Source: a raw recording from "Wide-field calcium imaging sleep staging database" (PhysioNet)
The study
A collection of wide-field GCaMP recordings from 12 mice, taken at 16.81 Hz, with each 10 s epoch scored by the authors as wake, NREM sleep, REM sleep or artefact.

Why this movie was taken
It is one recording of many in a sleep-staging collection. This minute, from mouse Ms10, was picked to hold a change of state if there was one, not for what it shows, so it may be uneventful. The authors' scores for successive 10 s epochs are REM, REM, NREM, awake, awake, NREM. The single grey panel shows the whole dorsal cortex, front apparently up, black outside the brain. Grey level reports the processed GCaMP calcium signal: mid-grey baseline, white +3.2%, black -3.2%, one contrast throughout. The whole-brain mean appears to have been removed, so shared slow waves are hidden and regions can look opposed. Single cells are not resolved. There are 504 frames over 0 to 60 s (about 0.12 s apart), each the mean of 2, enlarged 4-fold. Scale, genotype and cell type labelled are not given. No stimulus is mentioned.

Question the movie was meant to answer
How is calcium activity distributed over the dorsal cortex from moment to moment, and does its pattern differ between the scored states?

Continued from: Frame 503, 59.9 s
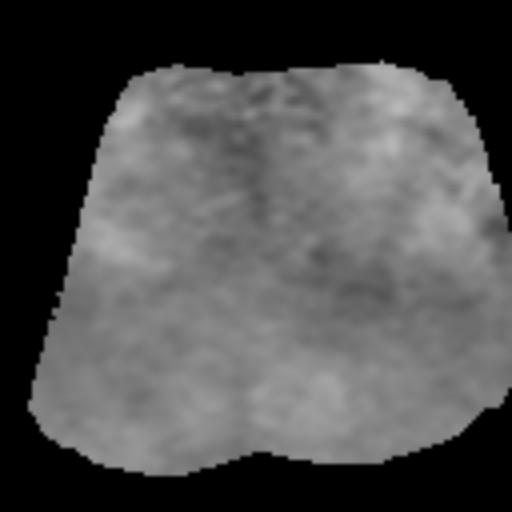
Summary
Thalamic input, callosal links and state-dependent neuromodulators shape which cortical areas are active, and GCaMP reports the pooled calcium of many neurons. Under the REM score, visual and medial posterior cortex lay above the cortical average, and the parietal-barrel band about 0.85% below it, on both sides. Over 15 s visual cortex eased from 1.4% to 0.4% while sensorimotor cortex rose from below average to above it. Lateral cortex of one hemisphere became active from about 14.5 s, and at 16 s opposite sign reversals at the two anterolateral edges marked a brain or head movement. The map did not come back: by 17 to 19 s the parietal-barrel low had largely lifted and sensorimotor cortex had become the low zone, and both changes largely outlasted the edge disturbance. This new layout continued unchanged across the REM-to-NREM boundary at 20 s and into the waking score. Sensorimotor cortex led for half a second at 33.1 to 33.6 s, then fell to a trough at 35.8 s. Contrast weakened after 54 s, and lateral somatosensory cortex rose bilaterally at 54.5 s and again by 59.9 s.

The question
The movie answers this partly. It shows the distribution: visual cortex usually leads, activity is broadly bilateral, and the rest of the map shifts over half a second to several seconds. There are two main layouts, and the switch falls at 16 s, inside an epoch scored REM. Most of the REM-scored time therefore has its own layout, while NREM (20 to 30 s) and waking (34 to 50 s) share similar ones. The movement at 16 s could be an arousal that ended REM, since 10 s scores do not time transitions. But the layout cannot be called a REM signature. In another minute from this mouse, a REM-scored epoch shows nearly the opposite map, with parietal-barrel cortex high and lateral visual cortex low, and a minute scored awake throughout also switches layout at about 20 s. Each recording has its own baseline, mean removal hides shared slow waves and brain-wide changes, and movement or blood volume contaminates many frames, especially 16 to 19 s.

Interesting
The slow brightening of midline, vessel-like spots through REM, and their turn to dark within a second or so at 16 s, followed the surrounding sensorimotor signal. In other mice, blood volume climbs through REM and reverses within seconds of waking (PMC7758068). An awakening at 16 s is a guess; confidence is high that the map changed, low about the cause. Electrical and muscle recordings with simultaneous reflectance imaging would test it.

Lateral cortex was active more than a second before the strongest displacement, after a smaller rise near 12.4 s. Face or secondary somatosensory neurons may fire before or during a REM twitch. Confidence is low, because the activity met the edge of the field, a strip that is disturbed in other minutes from this mouse too. Facial video and a calcium-independent reference channel would test it.

Lateral somatosensory cortex rose on both sides while parietal cortex fell at 54.5 s and again at 59.7 s, in closely matching patterns, both in the NREM-scored epoch. The earlier rise came with the disturbed edge nearly still, so movement alone is less likely. It may be a recurring thalamocortical or callosal motif. Confidence is moderate that the pattern recurs, low about its cause. Whisker mapping, many such events and callosal silencing would test it.

